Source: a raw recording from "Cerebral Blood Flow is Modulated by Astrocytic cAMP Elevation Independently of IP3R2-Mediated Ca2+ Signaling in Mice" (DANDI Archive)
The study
The authors ask whether raising cAMP in mouse cortical astrocytes changes blood vessel diameter, and whether this needs calcium release through IP3R2. cAMP is raised with bPAC, a bacterial enzyme that makes cAMP under blue light, expressed in astrocytes by AAV.

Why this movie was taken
It is one of many recordings, from the control group compared with bPAC mice; the record does not detail what the controls express besides the sensor. Male C57BL/6j mouse, 11 weeks, ketamine-xylazine anaesthesia; somatosensory cortex seen from above with a one-photon macroscope. Left: Pink Flamindo fluorescence in astrocytes (brighter when cAMP rises); vessels are dark, single cells are not resolved. Right: smoothed change from the first 18 s, black -12%, mid-grey none, white +12%. Blue light is on from 18.9 to 19.9 s; the even flash then is light leaking into the camera. The clip is an excerpt, 0 to 119.2 s, 150 frames about 0.8 s apart, each averaging four raw frames (5 Hz). Blood volume, movement and bleaching also change brightness; motion and bleaching are uncorrected. Scale not recorded.

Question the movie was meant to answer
In a control mouse, does the astrocyte cAMP signal or the appearance of the vessels change after a 1 s blue-light pulse, and if so when and where?

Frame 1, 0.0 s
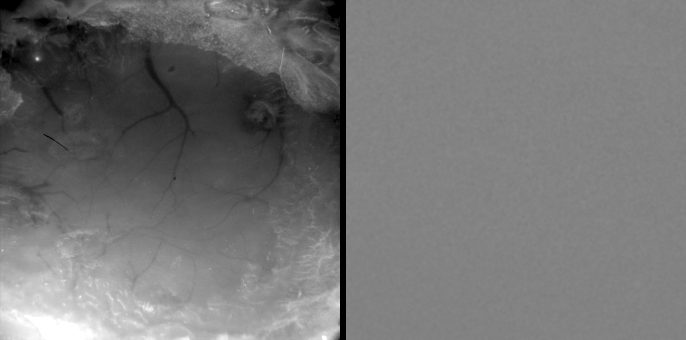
Astrocytes tile this patch of somatosensory cortex and wrap its vessels with endfeet, so they can sense neuromodulators and influence vascular tone. In other work, noradrenaline acting on their Gs-coupled β-adrenergic receptors drives adenylyl cyclase to make cAMP, which phosphodiesterases break down. Pink Flamindo reports that balance as a pooled glow from many astrocytes. Pial vessels branch across the surface as dark, tapering trees because haemoglobin absorbs light; the widest trunk splits into finer branches over the cortex, but one frame cannot tell artery from vein. Smooth muscle sets arterial diameter, and dilation brings in more blood, which would darken the tissue even if cAMP held steady.

The experiment will deliver one second of blue light. In bPAC mice that light makes cAMP directly in astrocytes; this control presumably lacks the enzyme, so it tests whether light, heating or anaesthetised physiology alone can move the signal or the vessels.

The cortex is now at rest, before any light. The change map is almost uniformly near zero, with no patch or vessel standing out, so astrocyte cAMP and blood volume sit close to their baseline averages. Ketamine-xylazine probably keeps noradrenergic drive low, since xylazine suppresses locus coeruleus firing, but absolute cAMP cannot be read here.

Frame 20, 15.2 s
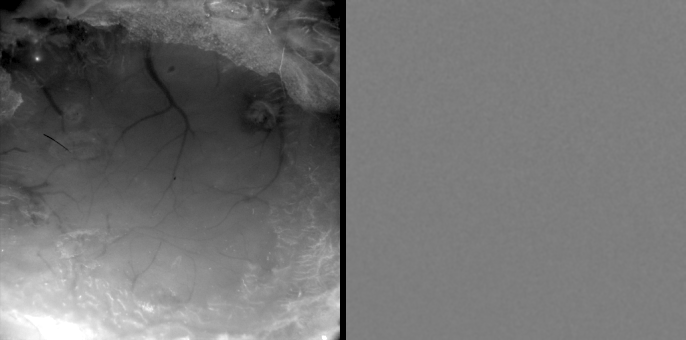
The astrocytes hold a steady resting cAMP level through these 15 seconds, with synthesis and phosphodiesterase breakdown probably in balance. Pink Flamindo dims only slightly, by well under one percent, and it does so evenly across the map, with no patch, wave or vessel standing out. A fall in cAMP shared by every astrocyte could look like this, but slow sensor bleaching is more likely because bleaching is uncorrected and the drift follows no anatomy. A small global rise in blood volume could also contribute.

The pial trunk and its branches keep the same visible course and width, so smooth muscle tone shows no change large enough to resolve here. Slow vasomotion of the arteries, known from other work, may still occur below this resolution. This sets the reference for the light pulse: a real response should depart from this faint downward drift, or follow vessels or patches of tissue.

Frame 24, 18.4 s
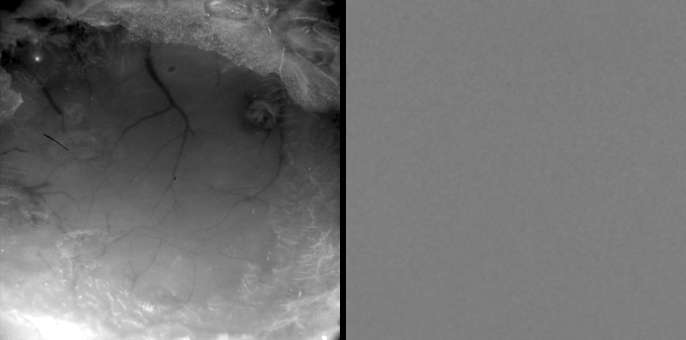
Astrocyte cAMP stays at its resting level up to the last moment before the blue pulse. Pink Flamindo holds within a fraction of a percent of baseline across the cortex, and the faint mottling in the change map reshuffles from frame to frame without following any vessel or patch of tissue, so it is probably noise rather than local cAMP signalling. No spontaneous surge of noradrenaline appears to have reached the astrocytes, since in other work that raises their cAMP over many seconds and would brighten broad areas.

The pial trunk and its branches also keep their width and course, and no vessel outline emerges in the change map, which argues against a sizeable swing in vessel diameter or a shift of the brain. The astrocytes and vessels therefore enter the pulse without a visible trend that could later be mistaken for a light response, apart from the slow, even dimming noted earlier.

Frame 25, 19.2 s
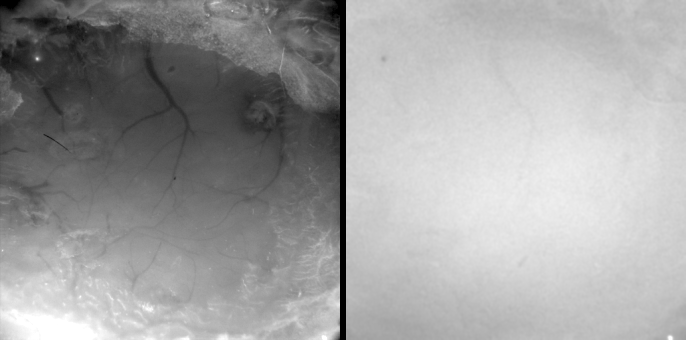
The cortex is now receiving its blue pulse, but nothing here shows that the astrocytes have made cAMP. The signal jumps by very roughly a tenth across the whole field within one frame, strongest over the central cortex. In other work, cAMP builds up over seconds as cyclase outpaces phosphodiesterase, and it would not rise together in tissue and window surroundings. The known leak of blue light explains the jump, and it hides any small cAMP change while it lasts.

The pial trunk gains slightly less than the tissue beside it, so it appears faintly in the change map. Haemoglobin absorbs blue light strongly, so the blood probably returns less of the leak. Dilation is a weaker explanation, because the trunk and its branches keep their width and smooth muscle usually needs longer to relax. Whether the astrocytes or vessels respond can only be judged once the light is off.

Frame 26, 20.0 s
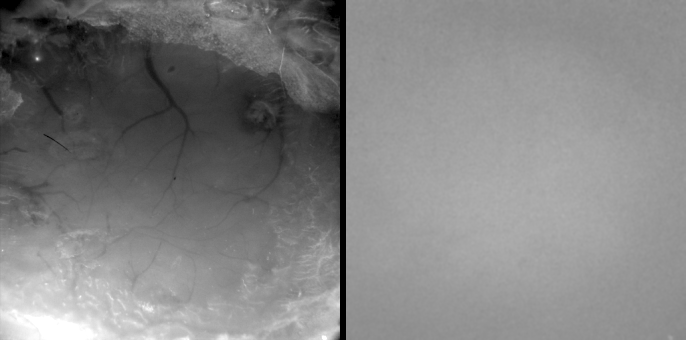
The astrocytes still show no cAMP response of their own as the pulse ends. The signal collapses within one frame, from nearly a tenth above baseline to only a few percent, far faster than phosphodiesterases would be expected to clear cAMP or the sensor to release it. That speed supports the earlier reading that the jump was leaked light.

The small remaining excess keeps the leak's broad, centre-weighted shape and extends into the window surroundings, where astrocytes cannot be its source. It is probably leak too, since a frame averaged over about 0.8 s can include the last moments of the pulse. A small early rise in cAMP cannot be excluded until the next frames show whether the excess vanishes or grows.

The pial trunk has faded back into its surroundings in the change map, and its branches keep their width, so smooth muscle shows no resolvable relaxation or constriction. The trunk's faint outline during the pulse therefore fits haemoglobin absorbing the leaked light better than a lasting change in diameter.

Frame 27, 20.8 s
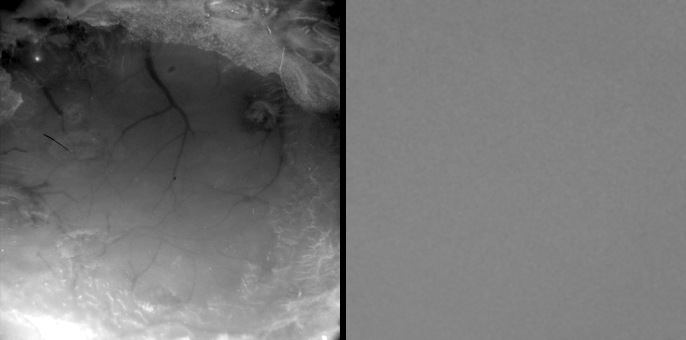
Astrocytes show no large cAMP rise in the first second after the light. The excess left in the last frame has almost gone, and the cortex is only about 0.4% above baseline. In a bPAC mouse from the same dataset, the cortex was about 24% above baseline at this moment and still rising, so light-driven cAMP of that kind is clearly absent here. That settles the question left open at 20.0 s: the excess was mostly leaked light.

The remnant is not quite even. The cortex sits roughly half a percent above its level just before the pulse, while the material at the window's far rim has gained less than half as much. A small cAMP rise could look like this, but so could a lingering effect of blue light on the fluorescent protein itself. Pink Flamindo is built on mApple (PMC5544736), and a related mApple-based sensor brightens after blue light without its ligand changing (PMC3586699).

The pial trunk and its branches keep their width, and no vessel outline is evident in the change map. Smooth muscle has not visibly relaxed or constricted, and the trunk's outline during the pulse left no trace, as expected if haemoglobin was absorbing the leak.

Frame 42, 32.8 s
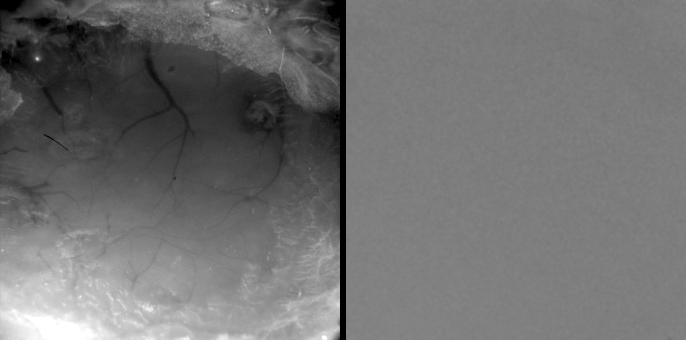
Astrocyte cAMP shows no substantial delayed rise in the 13 seconds after the pulse. The cortex falls from about 0.4% above baseline to near zero within a few seconds, lingers there until about 31 s, and ends about a quarter of a percent below. In a bPAC mouse from the same dataset, the signal peaked at 26% above baseline during this window. Indirect cAMP production, for instance noradrenaline acting on β-adrenergic receptors, is also not evident on any such scale.

One small trace of the pulse remains. Until about 31 s the cortex stays 0.1 to 0.4% brighter than just before the light, although it had been fading, while the far rim is back at or below its earlier level. The cortex therefore keeps a lead of about 0.3% over the rim that was absent before. A 200 ms pulse in the same mouse left no such lead. Photoactivation or uneven bleaching of fluorophores by the blue light could cause it, and a very small cAMP rise cannot be excluded.

Under ketamine-xylazine, stronger blue light dilated surface arterioles by about a quarter in mice without opsins, by relaxing smooth muscle directly (PMC5290324). Nothing like that happens here: the pial trunk and branches keep their width, and taken together the frames after the pulse show the trunk about 0.1% brighter relative to tissue, the opposite of added blood.

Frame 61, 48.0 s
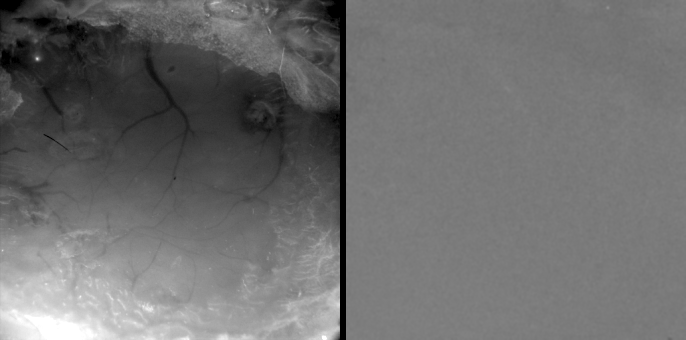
Astrocyte cAMP still shows no rise, now 28 seconds after the pulse. The signal drops by about 0.3% within a few seconds around 34 s and then stays nearly level. Cortex and far rim fall together, so the cause is more likely the illumination or detection than the astrocytes, with slow bleaching underneath. By now, noradrenaline or another indirect signal strong enough to matter should probably have brightened the tissue.

One feature follows anatomy: from about 37 to 41 s the pial trunk begins to show in single change maps as a very faint streak, about a quarter of a percent less dimmed than the tissue beside it. It strengthens the weaker trace present since shortly after the pulse. Averaged over 39 to 47 s, the first branch, the short vessel to one side and the long curved vessel opposite show the same sign, but only about 0.1%. If real, this could mean slightly less blood in the pial vessels, through narrowing or lower filling. It could equally reflect weaker bleaching over blood. A sideways shift fits less well, because it would lighten one edge and darken the other. The vessels keep their visible width, so a change in smooth muscle tone is not established.

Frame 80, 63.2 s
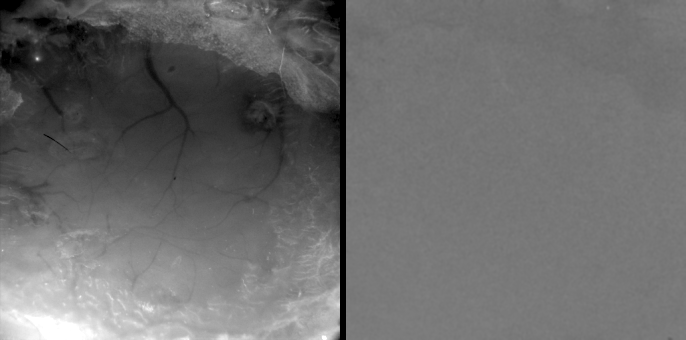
Astrocyte cAMP still shows no rise 43 seconds after the pulse, so neither a direct nor a slow indirect response is evident. Pink Flamindo dims by another third of a percent, gradually and without any patch or wave of cortex standing out. The material around the window's far rim, beyond the widest end of the trunk, is now visibly more dimmed than the cortex, by about 0.6%. Part of that gap dates from the pulse and the rest has built up slowly since. Astrocytes cannot account for dimming there, so bleaching, including of background fluorescence, gains support over a shared fall in cAMP.

The pial trunk keeps reappearing as the same faint streak, clearest along its middle stretch, so it is more than random noise. It stays near a quarter of a percent and does not grow steadily. Slight narrowing would remove some absorbing blood, but weaker bleaching over the vessel fits as well. The trunk and branches keep their visible width, so smooth muscle shows no established change in tone.

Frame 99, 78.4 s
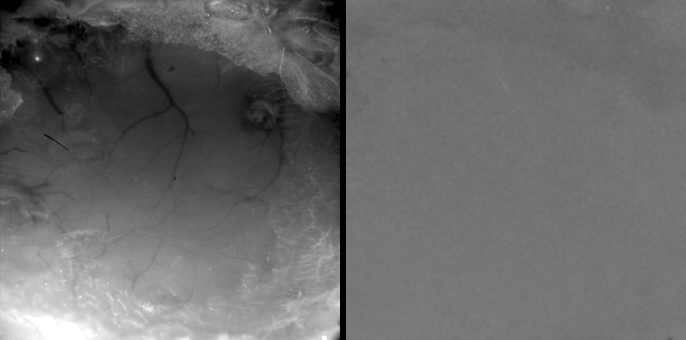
Astrocyte cAMP still shows no rise nearly a minute after the pulse. Pink Flamindo loses another 0.3%, with no patch or wave of cortex standing out, while the material around the window's far rim dims slightly further than the cortex. Bleaching, including of background fluorescence, remains the simplest cause, though a small shared fall in cAMP or a little more blood could hide within it.

The pial trunk stays about 0.2 to 0.25% less dimmed than the tissue beside it. Its outline seems to fade and return between single frames, but most of that flicker is no larger than the noise, and only a slight weakening around 70 to 75 s may be real. The vessels therefore give no good evidence of rhythmic vasomotion. A nearly constant offset fits a slightly lower blood content or weaker bleaching over the vessel. The trunk's edges also become slightly unequal, as a slow sideways drift of under 1% of its width would produce, but such a drift would not lighten the whole vessel. The trunk and branches keep their visible width, so no light-driven change in tone is established.

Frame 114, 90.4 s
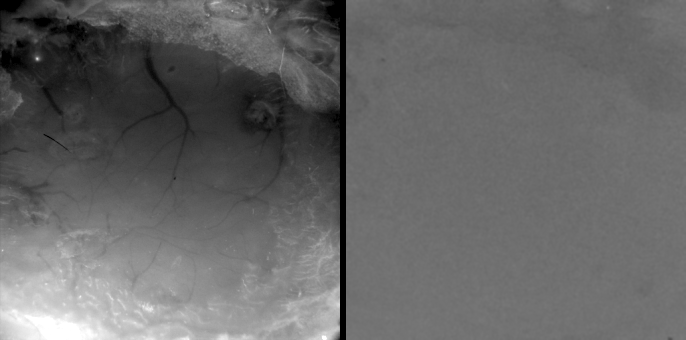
Astrocyte cAMP still shows no rise 70 seconds after the pulse. Pink Flamindo drifts down by about half a percent, to nearly 1.8% below baseline, without any cortical patch or wave. The far rim falls by a similar amount and reaches about 2.5% below. Bleaching therefore remains the simplest cause, with shared illumination changes perhaps adding to the dip at the end, and any small fall in cAMP or rise in blood volume hidden inside it.

The pial trunk neither builds up nor disappears: it stays about 0.2% less dimmed than the tissue beside it, and its first branch about 0.1%. Smooth muscle therefore shows no cycle of narrowing and widening that can be told from noise. An inert fibre lying over the window emerges faintly at about 84.8 s, as a pair of lighter and darker edges. It has no tone to change, so it reports the slow sideways drift of the preparation rather than physiology. The trunk lightens along its core, which that drift does not readily explain. No vessel visibly changes width, so a light-driven vascular response remains unsupported.

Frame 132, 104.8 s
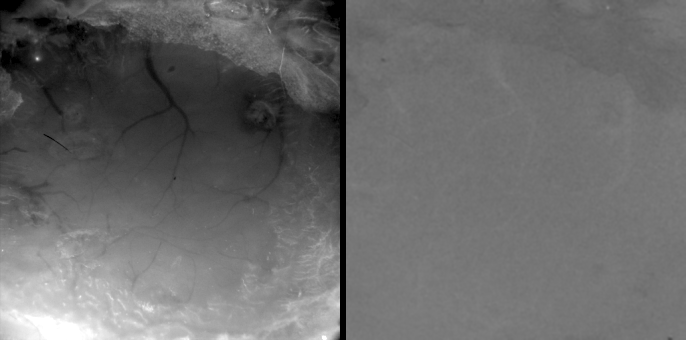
The pial vessels now probably hold slightly less blood, because their faint signal gain strengthens across the whole tree. Between about 93 and 98 s the trunk rises from about 0.25 to 0.4% above the tissue beside it. The first branch, the short vessel to one side and the long curved vessel opposite nearly double to about 0.2 to 0.3%, so by 104.8 s they stand out in single frames. Smooth muscle narrowing, or a fall in blood pressure or filling, would remove absorbing haemoglobin this way. The slow sideways drift seen in the inert fibre gives paired edges and did not jump at this time, so it fits less well, although a small focus change could contribute.

The cortex also recovers by about 0.4%. The far rim recovers too, by less than half as much, so part of the rise is shared illumination or detection and only about a quarter of a percent belongs to the cortex. Less tissue blood would explain vessels and cortex brightening together; a small cAMP rise would not lighten vessels more than their surroundings. Bleaching alone cannot reverse. This step begins over 70 s after the pulse with no visible width change, so it looks more like spontaneous drift than a direct light response.

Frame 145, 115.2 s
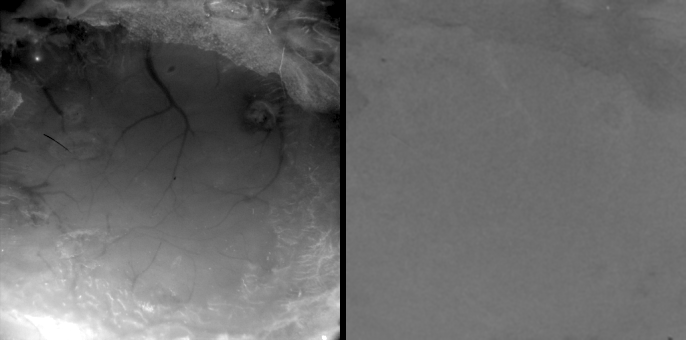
The pial vessels do not refill: the lightening that strengthened before 104.8 s persists. The trunk stays about a third of a percent less dimmed than its surroundings, the short side vessel about 0.3%, and the first branch and long curved vessel about 0.2 to 0.25%. Single frames show them more or less clearly because the change is barely above noise. The vessels therefore hold a slightly altered state for at least 20 seconds, which suits a slow change in blood filling or tone better than a brief vasomotion cycle. A slow focus change remains possible.

The cortex dims again by about half a percent, with no patch or wave. The far rim dims by the same amount, so this fall comes mainly from illumination, detection or bleaching rather than from cAMP or blood in the cortex. Measured against the rim, the cortex keeps the small gain it made by 104.8 s. About 95 s after the pulse, no vessel has visibly changed width and no cAMP rise stands out, so this control shows no clear response to the light.

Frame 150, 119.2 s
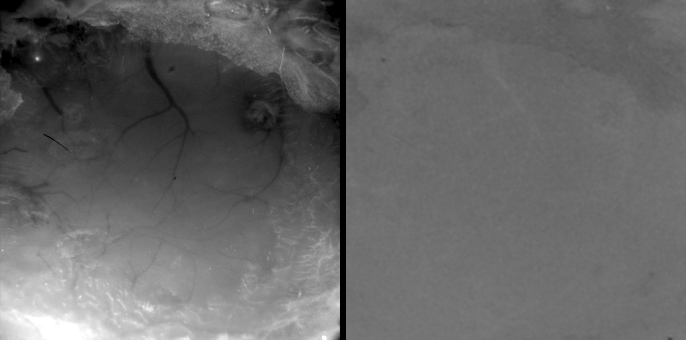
Astrocyte cAMP ends the clip without a clear response, 99 seconds after the blue pulse. Pink Flamindo changes by less than 0.2% over these last four seconds and finishes about 1.9% below baseline across the cortex and 2.9% below at the far rim. That leaves bleaching as the simplest lasting cause, with small changes in cAMP or blood volume possibly hidden in it. Two other control mice, and a bPAC mouse once its large response had subsided, ended at about the same level, so the drift does not depend on what the light did to astrocyte cAMP.

The pial trunk stays nearly 0.4% less dimmed than the tissue beside it, and its first branch and the long curved vessel about 0.2%. Their outlines come and go between neighbouring frames mainly through noise. The vessels have therefore not returned to their starting contrast, as if they held slightly less blood, although uneven bleaching could also contribute. With no visible width change, this control gives no evidence that blue light alone raises astrocyte cAMP substantially or dilates vessels, although changes below this resolution remain possible.

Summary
Astrocytes hold cAMP between cyclase synthesis and phosphodiesterase breakdown, and their endfeet wrap vessels whose smooth muscle sets tone. Pink Flamindo reports the pooled astrocyte cAMP, but blood in and above the tissue also absorbs its light.

Before the pulse (0 to 18.4 s), the signal faded evenly by about half a percent and the vessels looked steady. At 19.2 s it jumped by about 9% in cortex and 5% at the far rim, then had almost gone by 20.8 s, which fits leaked light. The cortex stayed 0.1 to 0.4% above its pre-pulse level until about 31 s, with no large rise. It then drifted to 1.8% below baseline by 90.4 s and 1.9% by the end, while the far rim reached 2.9% below. Bleaching is the simplest cause, with smaller ups and downs shared by cortex and rim.

The pial trunk became slightly less dimmed than its surroundings, by about 0.1% in the seconds after the pulse and a quarter of a percent from about 40 s. Between about 93 and 98 s the effect strengthened across the whole tree, to 0.4% in the trunk, and it persisted to the end. The vessels perhaps held a little less blood.

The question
Astrocyte cAMP showed no substantial response to the blue pulse, and no vessel visibly changed width. The movie answers this partly: it argues clearly against a large or lasting response, but not against a small one. In a bPAC mouse of the same dataset, the same pulse raised the signal by about 26%, peaking near 26 s and halving by about 62 s; here nothing comparable appears from 20.8 to 90.4 s. Any response during the flash is hidden, and the excess of a few tenths of a percent until about 31 s cannot be assigned to cAMP or to the fluorophore. Stronger blue light can dilate arterioles directly under ketamine-xylazine (PMC5290324), but these vessels did not widen and, if anything, lightened. That faint lightening begins soon after the pulse yet strengthens mostly more than 70 s later. It also develops in two other controls given the same pulse, more weakly in one, and weakly in this mouse after 200 ms. Without a recording lacking light, a link to the pulse can be neither shown nor excluded.

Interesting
1. The pial vessels lightened together between about 93 and 98 s and stayed so, while the cortex gained about a quarter of a percent on the far rim. This could be a lasting small fall in blood volume, from tone or blood pressure. I have moderate confidence that the change is real, because its size is many times the noise and an inert fibre shows only paired edges from slow drift, but low confidence in the cause. Diameter measurements with blood pressure recording, including no-light runs, would test it.

2. The trunk changed earlier and more than its branches. It may regulate its tone differently, or simply contain more absorbing blood, which makes small changes easier to see. My confidence is low. Identifying artery and vein from flow direction, then imaging diameter with two photons, would separate these.

3. The cortex gained about 0.3% on the far rim during the pulse and kept it, reaching 1% by the end. The step was absent after a 200 ms pulse in the same mouse. Blue light may photoactivate the sensor, whose parent protein mApple photoswitches (PMC5544736, PMC3586699), or bleach background fluorescence unevenly; a small cAMP rise is also possible. The step is fairly certain, its cause is not. A cAMP-insensitive sensor mutant and simultaneous haemoglobin reflectance imaging would help distinguish them.

